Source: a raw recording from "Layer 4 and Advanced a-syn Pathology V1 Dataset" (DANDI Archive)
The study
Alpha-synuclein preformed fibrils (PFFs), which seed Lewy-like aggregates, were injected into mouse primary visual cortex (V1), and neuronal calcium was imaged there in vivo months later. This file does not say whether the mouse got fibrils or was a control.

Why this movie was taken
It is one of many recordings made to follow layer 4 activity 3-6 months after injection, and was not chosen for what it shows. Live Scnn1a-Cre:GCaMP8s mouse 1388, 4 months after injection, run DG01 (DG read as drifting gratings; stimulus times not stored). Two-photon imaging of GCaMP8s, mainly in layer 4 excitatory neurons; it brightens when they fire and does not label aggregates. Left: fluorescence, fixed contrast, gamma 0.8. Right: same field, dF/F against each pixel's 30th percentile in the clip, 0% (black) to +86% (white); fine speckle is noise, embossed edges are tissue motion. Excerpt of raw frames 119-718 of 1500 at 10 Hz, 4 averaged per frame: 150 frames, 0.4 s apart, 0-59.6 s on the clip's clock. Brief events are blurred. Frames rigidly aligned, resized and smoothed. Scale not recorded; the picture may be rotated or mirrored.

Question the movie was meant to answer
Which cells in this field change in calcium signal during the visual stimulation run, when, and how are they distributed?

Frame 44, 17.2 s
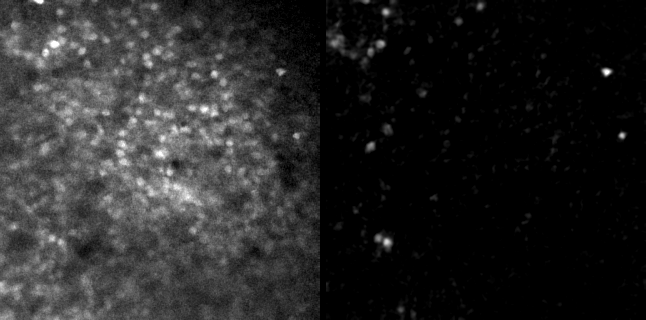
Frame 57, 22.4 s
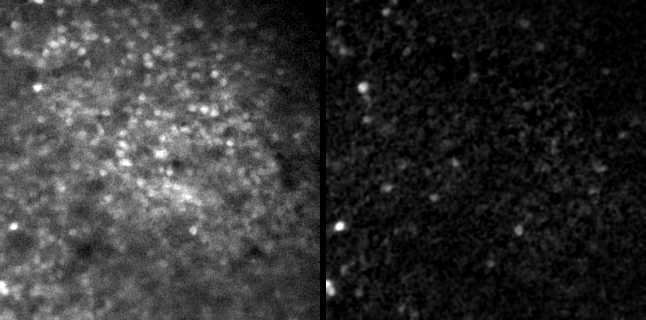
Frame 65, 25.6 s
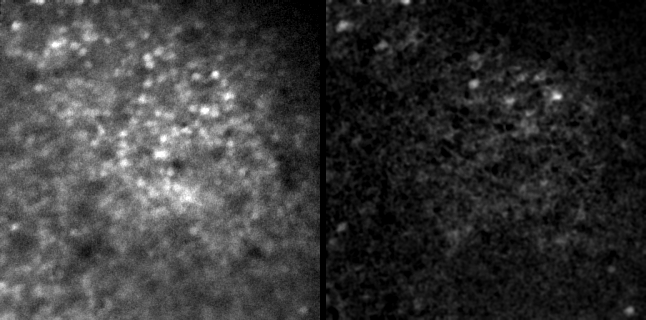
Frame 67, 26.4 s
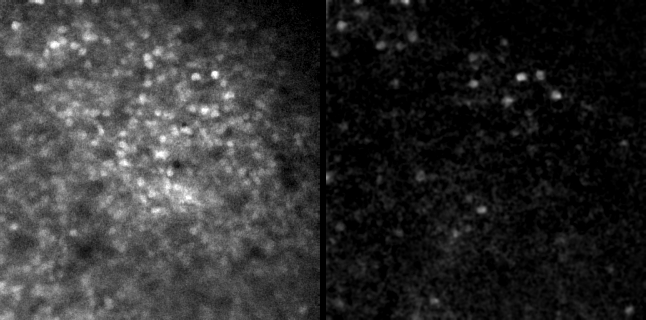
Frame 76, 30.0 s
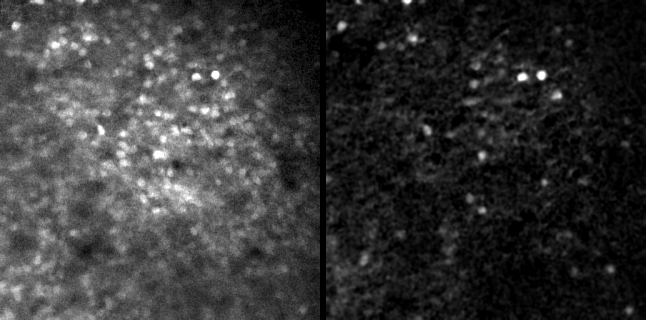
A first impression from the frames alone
A distributed set of layer 4 cells fires twice in nearly the same order, about 20-25 s apart. The notes treat the returns at 34-42 s and 42-49 s as two separate group recurrences. Together they look like one ordered sequence run twice. First pass: top-edge cell (about 13.6 s), left-hand soma and lower-left pair (about 15 s), upper far-right cell (about 16.5 s), left-margin and lower-left-edge cells (from about 19-20 s), soma higher on the left (22.4 s). Second pass: top-edge cell (about 33 s), left-hand soma (about 35.6 s), lower-left pair (38.8 s), upper far-right cell (41.6 s), then the left-side cells (about 44 s). The lag is not constant (about 20-25 s) and the two last steps merge in the second pass. The lower far-right cell (10-17 s) and the early central soma do not visibly return. A repeated grating order would give this sequence through tuning. A stretched lag with missing members would also suit internally generated sequential activity. The choice between them is inference.

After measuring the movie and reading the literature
Two cell groups return; ordered replay unproven
In one minute of imaging, two groups of visual cortex cells lit up and later lit up again in the same group order, but a repeated cell-by-cell order is unproven and the second group had also been active before the first.

The needed logs (stimulus times, pupil, running) do not exist here, so cause cannot be tested.

The returns are real. I chose groups using only the first 30 s: 17 cells active at 13.6-17.6 s (A) and 16 active at 20-24 s (B). In the unused second half, 11 of 17 A cells were more active at 34-41 s and 14 of 16 B cells at 43-49 s. Shuffled labels did not reach this contrast, nor did 0 of 56 rigid shifts of the whole population. The named cells return at the same positions. Motion, duplicate frames and display do not explain bouts lasting seconds in separate somata, and averaging or excerpting would blur or omit events, not create them.

One ordered sequence run twice is not shown. The reader left out a bout: half of the B cells (8 of 16) were already active at 7-13 s, before A. The group order is B-A-B, then A-B, and from the first bout the correlation is reversed (-0.63). The best order match over all windows (0.79) lies inside what shifted traces produce (0.81), and a spontaneous movie comes close (0.75). The population as a whole scarcely returns to the same pattern.

Order inside the groups is undecided, and here the measurements disagree. Threshold onsets give no order (0.03 and 0.10). Half-rise timing gives 0.67 in A (P=0.01) and 0.52 in B (P=0.08), but 30% and 70% thresholds give 0.12-0.39, none significant. Two passes in one clip cannot settle it.

Two causes remain. A 4 s component is present in all five visual runs and absent in the spontaneous one, probably the grating cycle, and layer 4 cells respond widely to gratings. Against a purely visual cause, population transitions here are not locked to 4 s (P=0.55), and correlations between cells persist from one half to the other as strongly in the spontaneous run (0.38) as here (0.34), and less in the three runs most strongly locked to the cycle (0.16-0.18). I therefore lean slightly towards slow changes of state or gaze, without direct evidence. In a 3-month movie overlapping this field the groups did not stay separate, but alignment was poor.

Recurring co-active groups in mouse V1, with and without gratings, are known in layer 2/3 (PMC8376248). What is left is one layer 4 field showing the same kind of thing. The record is silent and I found no source paper.

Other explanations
1. Internally generated ordered sequence, about 10%. For: half-rise order in A, rho=0.67. Against: threshold-dependent (0.34, 0.39), B also precedes A, best match inside the shift null.
2. Chance coincidence of long bouts, about 10% for the group return. Against: held-out 11 of 17 and 14 of 16, 0 of 56 rigid shifts. For: only one return per group was tested.
3. Motion, focus or display, under 5%. Residual shift <=0.5 px, frame correlation >=0.92, transitions unrelated to frame mismatch (r=-0.08); no duplicate frames. The shift-at-transition comparison was uninformative. Whole-field dips at 17-19, 37-38 and 49-51 s dim the display and are unexplained.
4. Processing of the raw data, under 5% for the bouts. Averaging 4 frames blurs order finer than 0.4 s; the clip-based 30th-percentile baseline hides steady activity; 60 of 150 s were seen, so other returns may be missed. None would make separate somata light up twice for seconds.
5. Fibril effect: untestable, injection unknown.

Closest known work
Nearest: PMC8376248 (opened at passages): layer 2/3 ensembles in awake mouse V1, spontaneous and with 2 s gratings, some lasting weeks. Same: co-active groups recurring with and without stimulation. Differs: layer 2/3, known stimulus times. Left as new: only that such groups are seen in one layer 4 field within one minute.
PMC7092962 (opened at passages): around 90% of layer 4 neurons respond to gratings, with broader tuning than layer 2/3. Same: makes a stimulus account plausible. Differs: no groups or sequences in passages read.
PMC10212951 (opened at passages): stimulus-specific rank-ordered responses in monkey V1/V4. Differs: spikes, early response to one stimulus.
PMC8643497 (opened at passages): layer 2/3 hyperactivity and synchrony in somatosensory cortex after striatal fibrils. Differs: area and layer, no sequences in passages read.
Abstracts only, not opened: PMC11015011, PMC10684504, PMC8389421.

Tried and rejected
- Replay stripe in similarity matrix: blocks, no consistent stripe. Block look in movies 192 and 248 was judged by eye; the 99th percentile off-diagonal value does not separate them (0.32, 0.34; main 0.38; another visual run 0.38).
- Fixed stimulus order from 4 s ON-OFF vectors: not clear here. An 8-cycle lag stood out in mouse 1780 only (0.07, P<0.001 before correction).
- Common stimulus phase from raw frame number: phases differ between files.
- Group persistence across months: the 3-month movie overlaps (shift 16 px, correlation 0.30). Pairwise correlations carry over weakly (r=0.066, shuffle 95% -0.02 to 0.023); A/B separation does not (within 0.06 and 0.07, between 0.08, P=0.68). Local residual shifts up to about 7 px weaken this.
- Early B bout against last B bout: no order (rho -0.01, 0.26, 0.19).
- My first claim of no order inside groups was dropped: the threshold test excluded the top-edge cell (pass 2 onset 32.8 s, window from 33 s), and half-rise timing gives positive correlations.
- Half-rise of the second top cell in pass 2 first landed on a later peak (40.4 s; threshold onset 34.4 s).
- Two searches for named V1 sequence papers returned none.

